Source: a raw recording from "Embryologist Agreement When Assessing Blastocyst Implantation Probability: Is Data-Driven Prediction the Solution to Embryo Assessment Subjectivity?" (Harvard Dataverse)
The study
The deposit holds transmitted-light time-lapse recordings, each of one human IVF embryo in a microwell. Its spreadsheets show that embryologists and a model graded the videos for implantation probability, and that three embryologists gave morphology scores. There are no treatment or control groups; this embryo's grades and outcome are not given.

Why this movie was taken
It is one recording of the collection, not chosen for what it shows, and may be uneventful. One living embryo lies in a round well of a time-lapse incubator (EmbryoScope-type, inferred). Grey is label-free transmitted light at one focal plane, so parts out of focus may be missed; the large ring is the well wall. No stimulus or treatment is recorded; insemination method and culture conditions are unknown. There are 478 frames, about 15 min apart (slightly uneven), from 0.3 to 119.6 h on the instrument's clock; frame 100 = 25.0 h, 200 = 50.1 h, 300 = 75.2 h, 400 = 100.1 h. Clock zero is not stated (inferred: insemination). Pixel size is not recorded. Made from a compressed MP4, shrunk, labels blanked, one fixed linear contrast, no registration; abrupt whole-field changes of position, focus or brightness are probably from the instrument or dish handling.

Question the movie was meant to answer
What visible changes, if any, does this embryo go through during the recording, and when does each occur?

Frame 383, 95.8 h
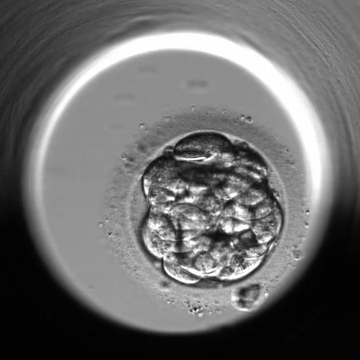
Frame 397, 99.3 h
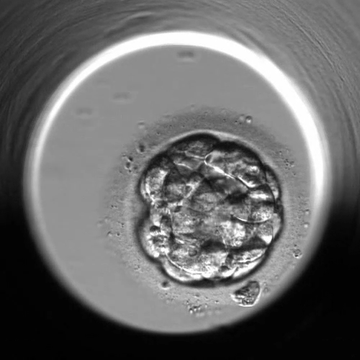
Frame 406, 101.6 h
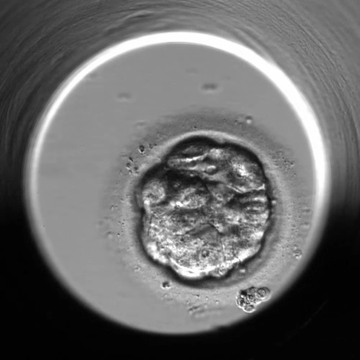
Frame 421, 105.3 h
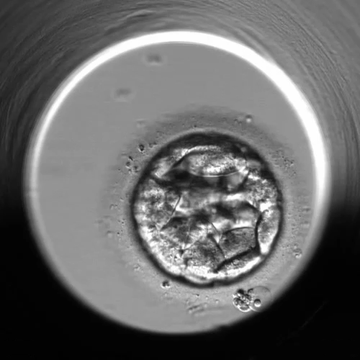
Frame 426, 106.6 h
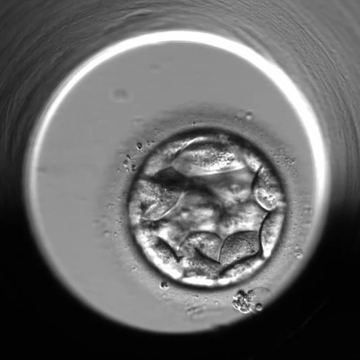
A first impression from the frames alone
Repeated partial contractions before a single blastocoel exists, then none during main expansion. Frames: the mass shrinks abruptly at 97.3 h, when a pale smooth-edged area also loses its outline. It shrinks more strongly at 101.6 h and again near 103 h. It refills by 105.3 h and then expands about 10 h or more without a visible contraction. Established: blastocyst collapse is usually described after a cavity has formed. Inference: several immature pockets may be tested and drained until junctions mature, and the contractions might help merge pockets or consolidate seals. Bursts of actomyosin tension (recompaction) are the main alternative.

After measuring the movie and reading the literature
Early human embryo deflates repeatedly before it inflates
Just before forming its fluid-filled cavity, this one human embryo abruptly shrank in the imaged plane three times over about six hours, regrew, and then swelled with no further visible shrinkage, a behaviour already reported in a large clinical time-lapse series.

First, what cannot be tested: one focal plane without a dye shows neither volume nor a leak. What is seen is area.

Between about 97 and 105 h this embryo swells towards its zona, loses cross-section within one 15-minute interval, and regrows, three times. Traced area relative to the zona falls from 0.967 to 0.927 at 97.3 h, 0.995 to 0.893 at 101.6 h and 0.931 to 0.868 near 102.8 h, against a median frame change of 0.008. Two of the three drops pass in every setting; the third misses the 0.03 mark in one, and the strictest setting adds drops I judge spurious. The contour sticks to the zona where a gap opens, so drops are probably underestimated. Debris moves at most 0.2 px per axis at the first two drops and about 0.5 px at the third, with steady sharpness, while kymographs show margins stepping inward. Recession is mainly at left, then mainly at right, then on both sides. A pale smooth-edged patch fades at the first drop only.

From about 105 h the embryo fills its zona and expands with no contraction in sampled frames or kymographs. My automatic trace failed late, so that part is visual.

Of three other recordings, one repeats it. QJYW_161 loses pocket fluid gradually over frames 410-417 and shrinks abruptly at 436-437 with several pockets visible; its trace is noisy. NSOY_802 and KOPC_1379 cavitate without it, and NSOY_802 contracts briefly and slightly as an expanded blastocyst. So 2 of 4 embryos do this, and it is not required for cavitation.

The best explanation is ordinary collapse during blastulation: an immature outer epithelium gives way, fluid escapes and is pumped back (about 75%). Actomyosin tension or a dividing cell could be the trigger or, for tension, the whole cause. The first reader's idea that contractions test and consolidate seals rests only on their order in one embryo.

Collapse before a full blastocyst is known. The nearest paper I opened, with 3288 blastocysts, finds 5.6% collapsing only before full blastocyst formation and 3.1% both before and after; the first starts at 106.6 +/- 8.2 h and shrinks the cavity by 23.9%, with longer blastulation and no loss of euploidy in the pre-formation-only group. What is left is the several-pocket stage and the changing sector, which one plane cannot establish. The dataset record mentions no contractions; its publication was not found in the open library and is unread.

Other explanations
1. Actomyosin recompaction, without net fluid loss: for, abrupt, partial, angular outline afterwards; against, slow regrowth and the fading pocket at 97.3 h. A single plane cannot exclude redistribution out of plane. Untested (needs a myosin inhibitor). About 15% as sole cause; it may also trigger a leak.
2. Rotation, refocus or drift: against, debris nearly stationary and sharpness steady, and the receding sector changes; for, internal cells rearrange at 411-412 and left debris moves 0.5 px at the third drop. About 4% overall, higher for the third drop alone.
3. A dividing cell opening a focal gap: a possible trigger raised in the discussion of PMC11247853; not visible here, cannot tell.
4. First reader's functional reading (pockets tested and drained until junctions mature; contractions merge pockets or consolidate seals): rests on order in one embryo. Two of four embryos cavitate without early contractions, so they are not required; one of those later contracts slightly. Untested; about 5%.

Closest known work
PMC11247853 (opened), nearest: 3288 human blastocysts in EmbryoScope, automated collapse detection. Same: collapses before full blastocyst formation (tB): 5.6% only before tB, 3.1% before and after; first pre-tB collapse at 106.6 +/- 8.2 hpi (ours 97-103 h on a clock inferred from insemination), shrinkage 23.9 +/- 4.5% of cavity area, duration 0.9 +/- 0.9 h; euploidy of pre-tB-only embryos 53.2% vs 50.0% without collapse; longer tB-tSB. Differs: cavity area rather than embryo area, successive collapses merged into one, and no description of several pockets or of receding sector in the passages read. Left as new: at most that last detail.
PMC6993166 (opened): contractions in 28.18% of 912, defined as only from the early blastocyst onward, attributed to weak tight junctions; only the largest counted.
PMC10546075 (opened): review; one included definition is area reduction after start of blastulation with embryo:zona ratio <=90%, which our 0.89 and 0.87 meet if 101-103 h is after that start.
PMC8933899 (opened): expansion curves; collapses only mentioned.
PMC8445475, PMC10656516 (abstracts only): microlumen coarsening theory and vesicle model; contractions not mentioned.

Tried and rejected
An edge tracer gave the same direction at all three drops (18542->17444; 19388->17128; 18547->17905, the last only 3.5%) but snapped to the zona in contracted frames. A texture contour followed outer debris and a texture mask filled the whole zona; both discarded, and the mask did not show the 389 drop. Late-expansion area unreliable after about frame 446. 'Part of cavitation in all embryos' rejected: not seen in two of four. 'Instrument artefact' unlikely on the debris and sharpness checks. 'Mature single cavity before 97 h' not seen in focus, but pale pockets are, so a small out-of-focus cavity is not excluded. Single-plane imaging, shrinking to 360 px and compression could not produce margin steps of 6-12 px, but a single plane can turn a shape change into an apparent area change.

